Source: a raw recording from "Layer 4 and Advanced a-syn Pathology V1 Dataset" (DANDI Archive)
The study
Alpha-synuclein preformed fibrils, which seed Lewy-like aggregates, were injected into mouse primary visual cortex (V1), and neuronal calcium was imaged there in living mice. Layer 4 was followed 3-6 months after injection in one mouse line; Thy1-jRGECO1a mice were used for the late stage, 11-13 months.

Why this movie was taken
It is one of many runs collected to follow cortical activity, here a spontaneous run of mouse 1160 at 12 months. The file does not say whether this mouse got fibrils or was a control. Two-photon imaging of jRGECO1a, a red calcium indicator in excitatory neurons that brightens when they fire; it does not label aggregates. Left: fluorescence. Right: the same field as rise above each pixel's 30th percentile in this clip, 0% (black) to +37% (white); fine speckle is noise and embossed edges are tissue motion. The clip is 59.6 s, 150 frames, about 0.4 s apart, cut from a longer run (raw frames 1653-2252 of 3000 at 10 Hz). Four raw frames are averaged per frame, with rigid alignment and smoothing in time and space, so brief events are blurred. Scale and depth are not given; the view may be rotated or mirrored.

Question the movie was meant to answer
What spontaneous calcium activity, if any, occurs in this field, where and when?

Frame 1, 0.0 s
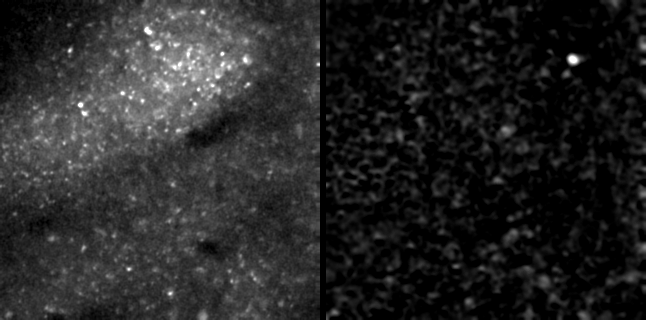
This is the visual cortex of a living mouse, where excitatory neurons carry jRGECO1a through their cell bodies, dendrites and axons. When such a neuron fires, voltage-gated channels admit calcium, the indicator binds it and brightens, then fades as pumps and buffers clear it; in Thy1-jRGECO1a visual cortex the signal halves in about 0.1-0.2 s (PMC6181368). In a spontaneous run no stimulus is imposed, so activity should reflect recurrent cortical input and the animal's internal state. Alpha-synuclein aggregates could alter this by disturbing synapses or excitability, but this mouse's treatment is unknown and aggregates are not labelled.

Labelled neuropil forms a brighter, punctate territory across the upper part of the field and a dimmer one below. The dark gaps are probably blood vessels. Many of the small bright points are probably jRGECO1a trapped in lysosomes, which stays fluorescent without reporting calcium (PMC4846379); others could be processes, small somata or lipofuscin. Baseline brightness alone does not show firing.

Most of the network is quiet now. One compact structure at the edge of the brighter neuropil stands well above its own baseline, matching a bright point in the fluorescence, so its calcium is probably raised, from an event already under way. Faint patches in the lower field, some rounded, might be weakly active cells but barely exceed noise.

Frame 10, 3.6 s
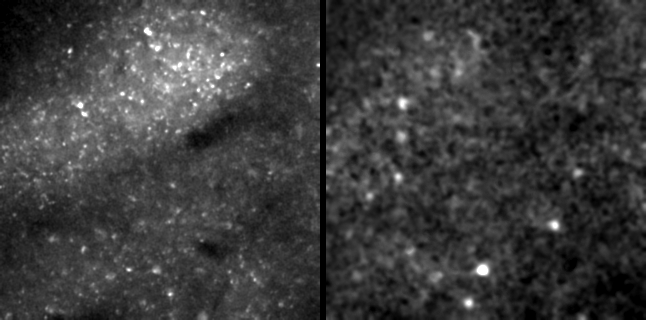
The network has gone from a deep, field-wide lull to a burst of activity. The structure active at the start lost its signal within 0.8 s and its bright point faded in the fluorescence, as expected when firing stops and calcium is cleared. The neuropil everywhere then sank about 10% below its usual level until 2.4 s, and almost nothing stood above baseline.

By 3.2 s several separate structures had brightened, the strongest in the dimmer lower neuropil, where a previously faint point now stands out in the fluorescence. By 3.6 s others had joined, along the flank of the bright neuropil and lower down. Their near-synchrony suggests shared drive, perhaps a cortical up state or arousal, recruiting a sparse subset of neurons.

The surrounding neuropil brightened by about 20% from the bottom of the lull, reaching one lower corner slightly later than the rest. Fine bright points kept their contrast throughout, so this is better explained by calcium in many small axons and dendrites than by focus or illumination. In other cortical recordings the neuropil signal follows the local field potential (PMC9950142). The early faint lower patches did not persist.

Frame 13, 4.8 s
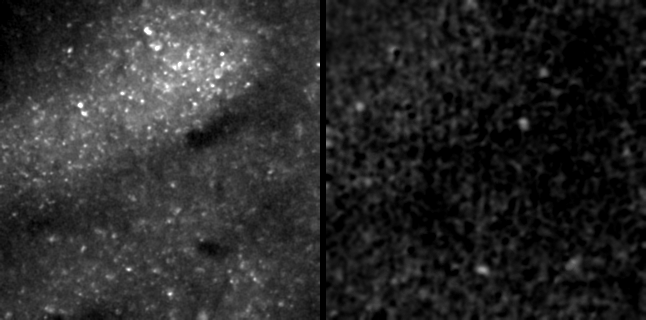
The burst is ending, and its participants go quiet at different times. The sites along the flank of the bright neuropil dimmed by 4.0 s and were essentially gone by 4.4 s. The strongest site, in the lower neuropil, stayed high through 4.4 s before falling sharply by 4.8 s. It probably fired longer or more strongly, since prolonged spiking keeps admitting calcium while pumps clear it.

Activity also reached new members late. A compact structure within the bright neuropil rose at 4.0 s, held through 4.4 s and is now fading, while another beside the upper presumed vessel emerged more slowly and is still raised. So the recruitment was staggered over about a second, as expected if a shared network drive reaches neurons unevenly.

The neuropil has lost only about a third of its rise and remains well above the lull that preceded the burst. Shared drive has probably weakened without being fully withdrawn, while the compact sites follow their own time courses. Other faint spots at 4.8 s are too weak to call.

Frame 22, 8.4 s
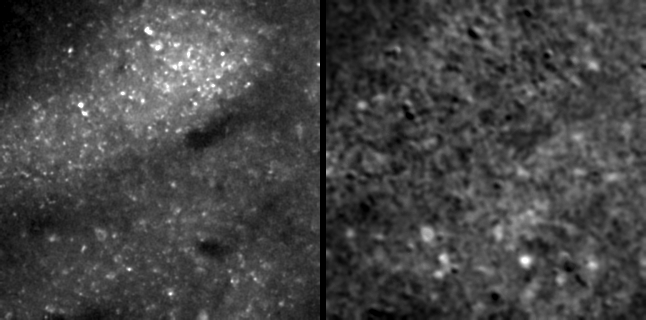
The network fires in two different ways here: one site keeps firing through a weak shared rise and the quiet after it, then a wider burst recruits many. By 5.6 s a compact structure among the bright points beyond the lower presumed vessel had brightened strongly, with a short streak beside it that could be a neighbouring process, while the neuropil rose modestly around 6 s. The structure was still raised at 7.2 s, when that rise had ebbed and the rest of the field was nearly silent. A plateau of about 2 s suggests repeated spiking, since one brief calcium entry should have largely cleared. A weaker site below the upper vessel had faded by then.

From 8.0 s a new group rose together in the lower neuropil, stronger by 8.4 s. One member now shows as a ring in the fluorescence, probably a cell body with an indicator-free nucleus. The surrounding neuropil rose too, while the upper vessel stayed darker, as expected if many axons and dendrites share the drive. Embossed edges show that tissue moved slightly, so weak spots beside bright points are uncertain. The earlier site dimmed against its surroundings by 8.0 s but was not clearly lost.

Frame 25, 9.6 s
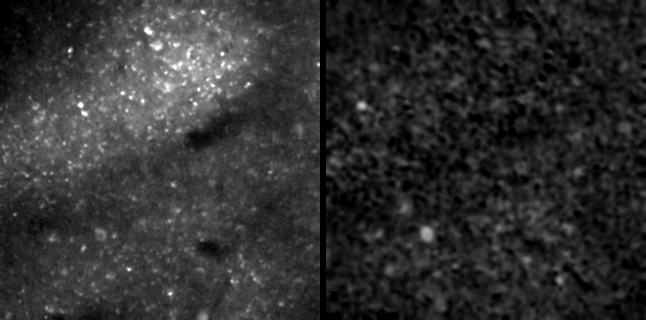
The second burst is shutting down, again in a staggered way, and one neuron outlasts the rest. The ring-shaped cell in the lower neuropil has stayed raised almost unchanged from 8.4 s to now, while its neighbours faded. Continued spiking is the likely reason, since calcium from a single brief burst should have visibly decayed by now. Its signal fills a rounded, soma-sized area, which strengthens the reading that it is a cell body.

The strongest site at 8.4 s declined stepwise and is nearly gone. Two sites peaked later. The one beyond the lower presumed vessel, at 8.8 s, lies where the long plateau occurred from 5.6 s, so that neuron probably resumed firing. The other, on the far flank of the bright neuropil, was strong at 8.8 and 9.2 s. Both are now fading, though a motion edge lies beside the first.

The neuropil signal held through 8.8 s, then lost about half its height by 9.6 s and settled at a moderate level, consistent with shared synaptic drive weakening rather than ending.

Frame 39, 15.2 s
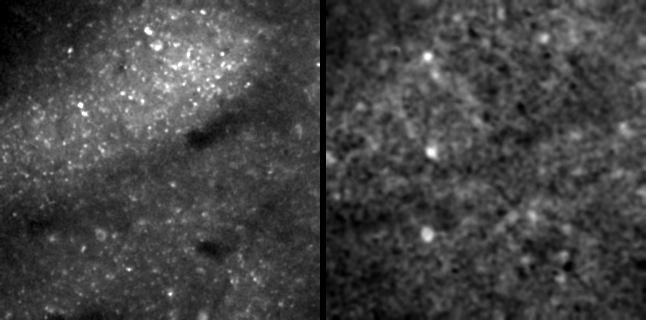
The network cycles through a third burst, a brief quiet and the start of a fourth, with mostly different members each time. A site at the outer edge of the bright neuropil was the strongest at 10.4 s, while the ring-shaped cell stayed moderately raised. By 12.4 s activity had spread through the lower neuropil, where one site beyond the upper presumed vessel was strongest and outlasted most others into 13.2 s, when the field was nearly silent. That site was also raised, more weakly, in the first burst, so it is a repeat member.

The ring-shaped cell is the other recurrent member. Its calcium sank to a low level by 13.2 s, then climbed again through 14.4 s to a strong signal now, so its earlier plateau ended and it probably resumed spiking.

Two compact sites in or beside the bright neuropil have joined it. A faint oblique streak trails from the upper one, possibly a dendrite or axon. The neuropil has risen widely since 14.0 s with no measurable tissue shift, consistent with renewed shared drive. Changing membership suggests a common drive that recruits whichever neurons are near threshold, with some cells reaching it repeatedly.

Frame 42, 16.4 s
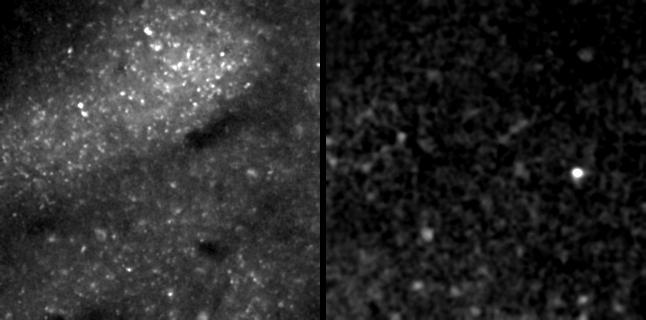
The fourth burst has ended across the network, but one late recruit is still climbing. Beyond the upper presumed vessel, a structure faintly raised at 15.6 s was strong by 16.0 s and now reaches the top of the display range, while almost everything around it goes quiet. It is the same site that led and outlasted the burst at 12.4 s. The fluorescence now shows a rounded, soma-sized body there that was barely visible at 15.2 s, so this is probably a neuron that fires in separate bouts and whose spiking outlasts the shared drive.

The diffuse neuropil signal held through 15.6 s, then fell steeply while the tissue kept its position and focus, so shared synaptic drive has probably been withdrawn. The faint streak along the vessel's edge could be a process. The ring-shaped cell stayed high until 16.0 s and is now dimming, probably because its firing has slowed and calcium is being cleared.

The upper site in the bright neuropil faded by 15.6 s as a spot on its streak brightened, so these may be separate structures, not one neurite as suggested earlier.

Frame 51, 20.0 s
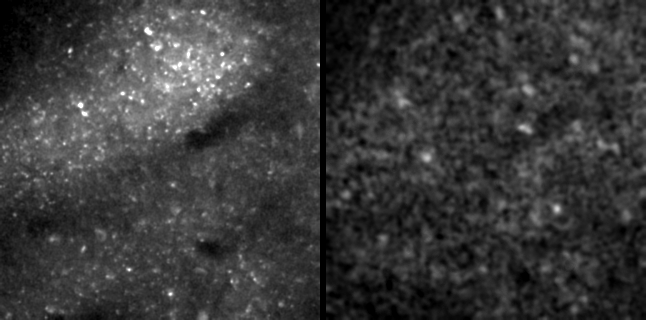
The network empties out for about two seconds, then begins a fifth, more diffuse rise. The late recruit beyond the upper presumed vessel stayed near its peak at 16.8 s, with a faint tail that might be a proximal dendrite, and was back at baseline by 17.6 s. That suggests its spiking stopped soon after 16.8 s and calcium was cleared quickly. The ring-shaped cell also went quiet, and only weak lower sites flickered at 17.6 s before near silence at 18.4 and 18.8 s.

One small structure near the lower vessel was already faintly raised at 18.4 s, kept its place through the lull and is clearer now, so it may have been active before the shared rise.

By 20.0 s neuropil across most of the field has risen by about 10% from the lull, but no site is strong and the ring-shaped cell has not joined. The tissue has not shifted or lost focus, so this is probably widespread synaptic input and axonal firing that has made few neurons here fire strongly so far. The spot on the upper vessel's edge could be a process or partly a motion edge.

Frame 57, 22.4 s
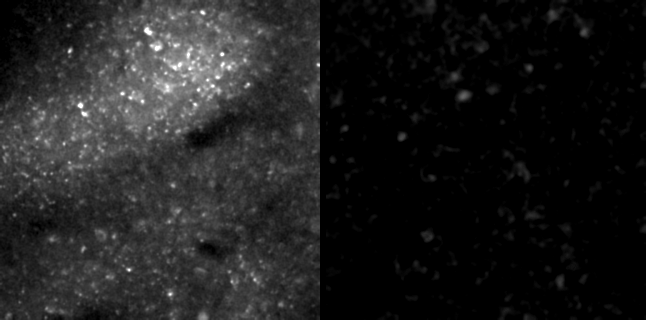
The fifth, diffuse rise has matured into a burst with strong, staggered members and is now ending. The small structure that preceded the rise near the lower presumed vessel was lost by 20.4 s, while a separate neighbour beside that vessel brightened, peaked at 20.8 s and faded. A compact site on the flank of the bright neuropil came up fast at 20.8 s, peaked at 21.2 s and was nearly gone by 22.0 s.

The ring-shaped cell joined after all, raised from 20.8 s through 22.0 s, though more weakly than before; it probably fired fewer spikes.

The neuropil eased by 22.0 s, then almost the whole field dropped below its usual level within 0.4 s. Fine bright points kept their contrast while the neuropil between them dimmed, so neither a focus shift nor weaker illumination explains the fall. Calcium probably dropped together in very many axons and dendrites, as when the cortex enters a down state. A patch within the bright neuropil, emerging since 21.6 s, persists through it, probably as a late recruit.

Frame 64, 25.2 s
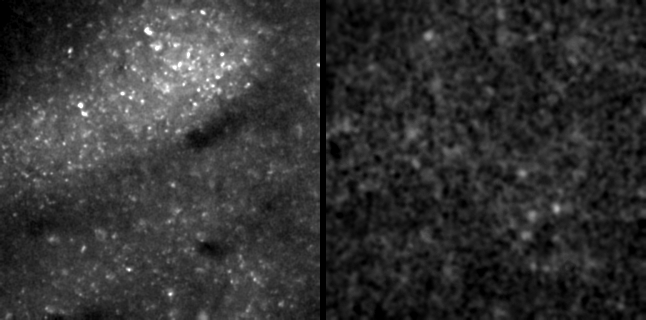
The cortex passes through a deep, field-wide lull of about 1.5 seconds, and a sixth, weak event is starting. From 22.8 to 24.0 s neuropil everywhere sat 8-10% below its usual level, the ring-shaped cell reached its lowest point, and the late patch in the bright neuropil was lost. The tissue neither shifted nor blurred, so activity probably fell together across most labelled axons and dendrites, as in a cortical down state. No electrical recording confirms that state.

One compact site just beyond the lower presumed vessel rose at 23.6-24.0 s against that dark field and lingered faintly at 24.4 s, so it probably fired almost alone.

The neuropil signal then returned, leading by roughly 0.2 s beyond the end of the bright neuropil and filling the field by 24.8 s. That slight lead could mean drive arriving from one side. The present haze also fills the vessel shadows, probably because labelled tissue above and below contributes scattered light. A few compact spots between the two vessels, emerging since 24.8 s, are better candidates for strongly firing cells, though still weak; the ring-shaped cell has not clearly joined.

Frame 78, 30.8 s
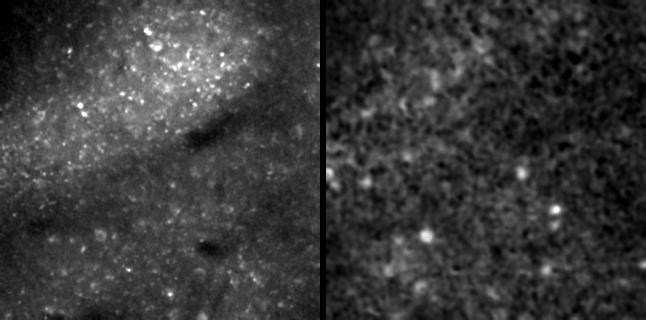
The ring-shaped cell now fires through at least two population events. It has joined clearly by 26.0 s, stays raised at every sampled moment while other members change, and is strongest at 30.0 and 30.8 s, when its ring stands out in the fluorescence. A plateau of nearly five seconds needs repeated calcium entry, so it is probably spiking persistently, perhaps because it is more excitable or receives stronger input.

The compact spots between the vessels brightened by 26.0 s and were gone by 27.2 s, supporting a sixth, sparse event. Two of those sites then returned: one peaked at 30.0 s and is fading, while the other was weak then and is strong now. This suggests a recurring local subset, so membership is less random than I proposed earlier.

Between these events the neuropil stayed raised and single sites took turns. The lower-neuropil site that was strongest in the first burst fired again around 28.0 s, with another in the bright neuropil, and a far-flank site followed at 28.8 s. A structure on the upper vessel's edge stayed raised from 27.6 to 29.6 s, probably real, although motion can brighten such a border. The streaky bright neuropil now may be partly motion.

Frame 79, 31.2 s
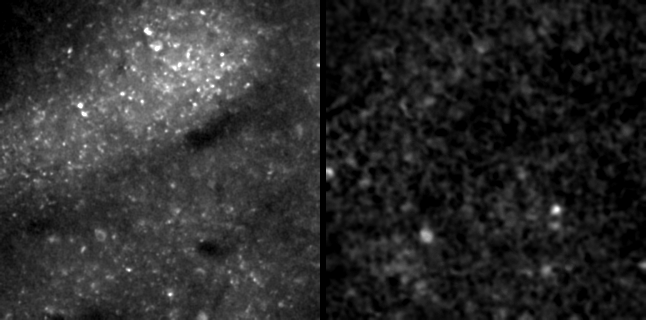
The population event that peaked around 30 s is ending, and once again its members go quiet at different rates. The compact site between the vessels that was already fading has sunk almost into the background within 0.4 s, whereas its partner, the later riser, remains strong. The ring-shaped cell is also still raised but slightly dimmer, so its long plateau may be starting to decay as spiking slows and pumps clear calcium. One site at the field's margin, beside the bright neuropil, persists too, while the nearby compact site has dropped to a faint trace.

The diffuse neuropil signal has fallen across most of the field, including the bright territory, as expected if shared synaptic drive is withdrawn. The tissue has not moved or blurred measurably, so the fall is probably neural, and the uneven survival of compact sites again shows cells leaving the event individually. A thin curved streak in the bright neuropil keeps its place while dimming; it could be a neurite or a motion edge.

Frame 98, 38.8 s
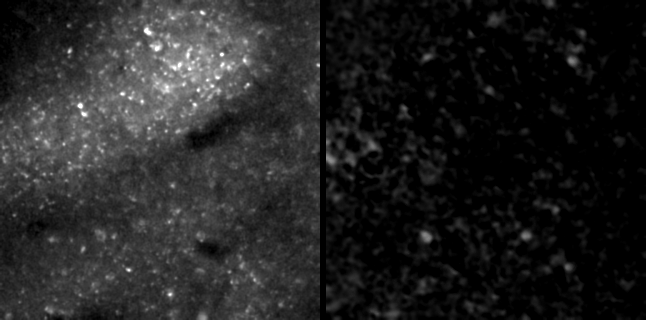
The network drops from the shared burst into scattered, low-level firing, while the ring-shaped cell keeps going. Its signal sank by 32.4 s but stayed above its floor at every sampled moment, then climbed to a strong peak at 37.6 s and is now moderate. So the decay I suspected at 31.2 s was only partial; it probably kept spiking at a varying rate. The late-rising partner between the vessels dipped at 32.0 s, brightened again at 32.4-32.8 s in a second bout, and was gone by 33.6 s.

Other sites then took turns. A lower-neuropil site climbed from 35.2 s, peaked at 36.4 s and faded by 37.6 s. A compact body beside the lower vessel was raised around 36.4 s, lost at 37.6 s and has returned, probably as separate firing episodes. The site at the outer edge of the bright neuropil that fired at 10.4 s was active again, peaking at 38.0 s.

At 37.6 s the neuropil rose by a few per cent with the ring cell, then fell by 38.8 s, perhaps from brief, weak shared drive. The mesh-like signal at the bright neuropil's margin now is too irregular to assign to cells.

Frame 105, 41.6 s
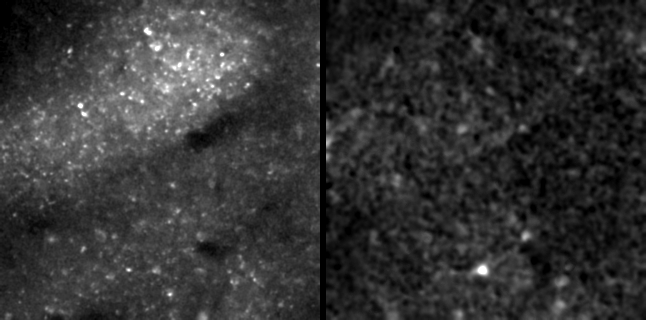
The long-firing ring cell finally falls silent, and the network passes from sparse firing into what may be another shared rise. The ring cell's signal held almost level through 40.4 s, then fell to the background within about 0.8 s, by 41.2 s. A plateau followed by so quick a fall suggests that its spiking stopped fairly abruptly and pumps then cleared the calcium.

Another neuron takes over. In the lower neuropil, a compact structure not visible at 40.8 s was strong by 41.2 s and now reaches the top of the display range, probably from a short burst of spikes. It lies where the strongest site of the first burst fired, and fired again at 28.0 s, so it is a recurrent member. Faint streaks beside it could be neurites. It led the diffuse neuropil rise, which became clear only at 41.6 s, but one such sequence cannot show that it drove it.

The body beside the lower vessel, weak from 39.6 s, has returned with that rise. The site beyond that vessel is already weaker than at 41.2 s. The new site rose sharply and locally before the neuropil did, as expected for a cell's own firing.

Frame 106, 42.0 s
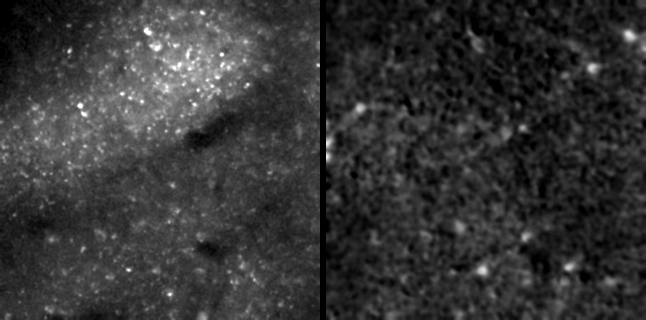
The suspected shared rise now has separate participants, so a new population event is probably under way. Within 0.4 s two compact structures light up near the end of the bright neuropil, one at its margin and one in the dimmer tissue beyond. Neither stood out at 41.6 s, and a steady spot near the upper vessel kept its place, so a sideways shift is unlikely to have created them. Other sites sharpen on the neuropil's far flank and beyond the lower presumed vessel, and a weaker one emerges between that vessel and the ring cell, which has not clearly rejoined.

The lower neuron that led is already fading, so its spiking has probably slowed as these others join. The body beside the lower vessel persists. This sequence fits shared input bringing scattered neurons to threshold at different moments, rather than one cell driving them.

The diffuse haze has not grown, and dark pits in the bright neuropil suggest slight movement, so the compact sites remain the better evidence.

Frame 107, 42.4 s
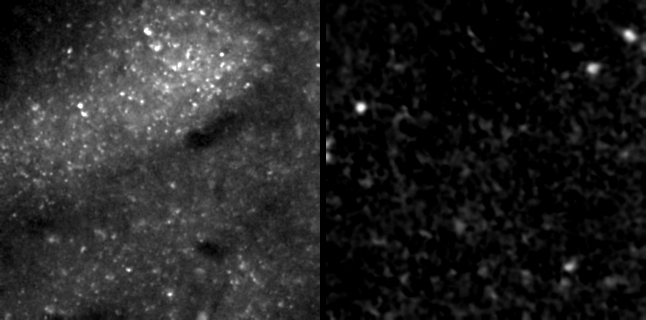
The shared part of this event is already over, and a few neurons now outlast it. Within 0.4 s the diffuse neuropil signal collapsed across the field, as expected if synaptic drive is withdrawn. The tissue stayed in place and its fine bright points kept their contrast, so a focus or brightness shift is an unlikely cause.

Single sites behave very differently from one another. The compact structure on the bright neuropil's far flank brightened as its surroundings darkened, so its calcium was probably still rising from recent spikes. The two late recruits near the opposite end of the bright neuropil stay strong, while the site beyond the lower presumed vessel is dimmer but still clear above its surroundings.

The lower neuron that led the event has sunk almost into the background, about 0.8 s after its peak, as expected when a short spike burst ends and calcium is cleared. The body beside the lower vessel has faded too, and the site between it and the ring-shaped cell is only a trace. The ring cell still has not clearly rejoined.

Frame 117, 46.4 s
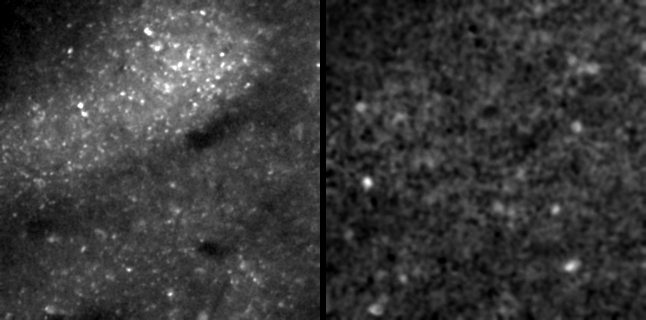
The network falls into two deep troughs, as deep as the earlier lulls, broken by one persistent site, and then a new population event begins. The late recruits near the bright neuropil's end and the far-flank site are gone by 43.2 s, probably as spiking stopped and calcium was cleared. The site beyond the lower presumed vessel alone stands out then, strengthens at 43.6 and 44.0 s and weakens by 44.4 s, so it probably fired again without much company.

Neuropil everywhere is about 10% below its usual level at 43.2 s, partly recovers by 44.0 s and sinks again by 45.2 s, when nothing clear rises above baseline. Fine bright points stay sharp through both troughs, so they probably reflect real, widespread loss of activity, like brief down states.

By 46.4 s signal has returned everywhere, within about 0.8 s, as expected if shared drive restarts. Compact sites stand above it: strongest at the bright neuropil's lower margin, then the persistent site, returning. Weaker ones appear beside the upper vessel's end, between the vessels and low in the field. Shared drive may be recruiting both repeat and new members, but the ring-shaped cell has not clearly joined.

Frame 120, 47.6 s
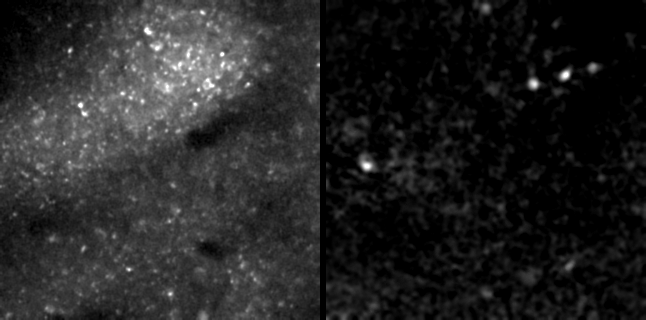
The population event peaks and collapses within about a second, while a few neurons near the upper presumed vessel are recruited one after another. The neuropil grew by 46.8 s to among its highest levels so far, then lost about 10% by 47.6 s. The tissue held its focus, so shared synaptic drive probably strengthened and was then withdrawn.

Three compact sites follow in sequence, from dimmer tissue into the dense bright neuropil. The outermost is strong at 46.8 and 47.2 s and now fading, the middle one brightens from 47.2 s, and the innermost is strong only now, with a ring-like outline suggesting a cell body. Each keeps its place, so these are probably separate neurons reaching threshold at different times; one sequence does not establish a travelling wave.

The site at the bright neuropil's lower margin had largely faded by 46.8 s. A separate neighbour now fires in step with the middle site, although they lie at opposite ends of the bright neuropil. The persistent site beyond the lower vessel stayed strong through 47.2 s and has weakened.

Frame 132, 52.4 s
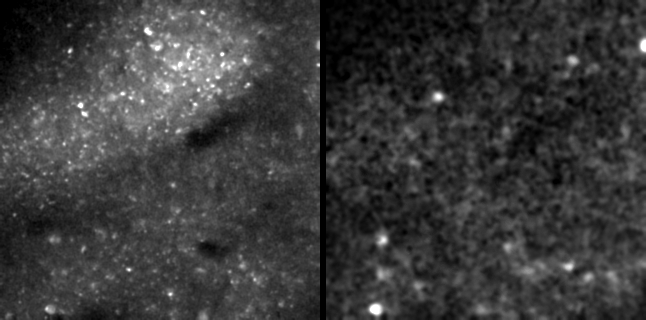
Neurons fire in repeated bouts here, and the lower neuropil supplies members that rejoin together. Near the upper vessel, the inward sequence did not continue: by 48.4 s the innermost cell was silent, the fading outermost had re-brightened, and a fourth structure beside it, at the position of the site active at 0.0 s, fired and outlasted them into 49.2 s. That argues against a wave travelling inward.

At 48.4 s the site beyond the lower presumed vessel and a rounded, soma-sized body at the lower field margin were also strong. Both weakened by 49.2 s, were lost at 50.0 s, and returned by 50.8 s, strengthening at 51.6 s. The site is now declining while the marginal body stays high. Their repeated pairing suggests common input or similar excitability.

The neuropil dipped at 49.2 s and has risen by about 10% since, with new recruits in the bright neuropil, at the field's edge and low in the field, so another shared event is under way. Its rise is strongest beyond the lower vessel, where the streaks may be active processes; the tissue itself has barely moved.

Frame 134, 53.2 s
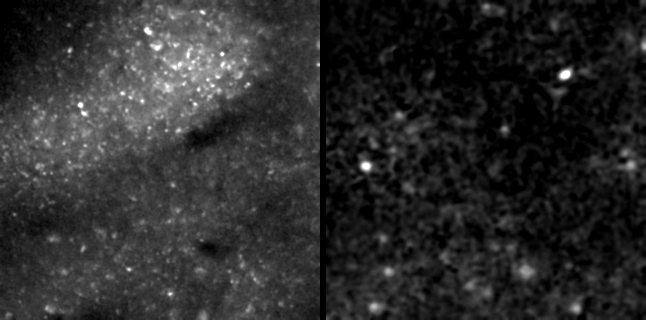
The shared event is already ending, and a pair of repeat members outlasts it. The diffuse neuropil signal held through 52.8 s, then fell steeply by 53.2 s, probably because synaptic drive was withdrawn, since the tissue kept its focus.

Two compact structures near opposite ends of the bright neuropil go the other way: each had begun to rise at 52.8 s and is strong now, so their calcium was probably still rising from recent spikes. They are the same two that fired in step at 47.6-48.0 s, again as the neuropil fell, so they may share an input that arrives late. A rounded, soma-sized body next to the lower vessel also rose from 52.8 s and held, probably a neuron recruited late.

The earlier members drop out. The bright-neuropil recruit faded by 52.8 s and is lost, and the edge site has dimmed. The marginal body and its partner beyond the lower presumed vessel decline together, though the body keeps more signal, which fits their earlier pairing. The spots along the streaks near the lower vessel have mostly vanished with the neuropil rise, so they may have been active processes, with motion a lesser possibility.

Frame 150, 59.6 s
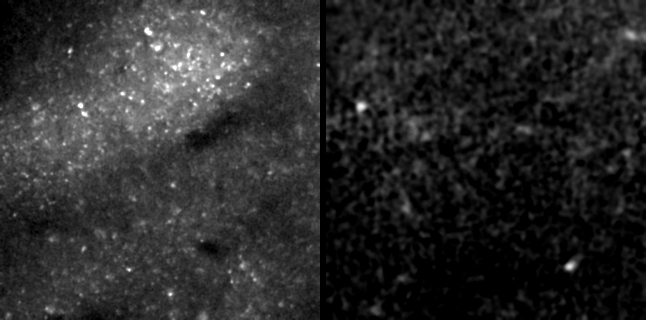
The network produces one more compact burst at 55.2-56.0 s and then ends the clip with a few isolated sites. The far-end neuron near the upper vessel stays raised from 53.2 to 56.4 s, so it probably spiked repeatedly. Its partner at the opposite end of the bright neuropil is lost at 54.4 s and returns strongly at 55.2 s. By 55.6 s the neuropil has risen too and the pair is joined by a second site and a large, angular body within the bright neuropil, probably a pyramidal cell soma, and by others low in the field and at its edge.

The neuropil then falls to a last trough at 56.8 s. A close neighbour of the far-end neuron, active at 54.4 s and absent at 55.2 s, starts again at 56.0 s and peaks at 56.4 s. It begins while other sites are still bright and is the site that fired at 0.0 and 48.4 s, so these are probably separate firing bouts, although the tissue moves slightly here.

At 57.6 s one weaker site nearby is clear, fading by 58.4 s. Now two repeat members are raised: the far-flank site seen at 8.8 and 42.4 s, and the persistent site beyond the lower presumed vessel.

Overall, spontaneous activity here is staggered, with many recurring members; without a known treatment, none can be ascribed to alpha-synuclein.

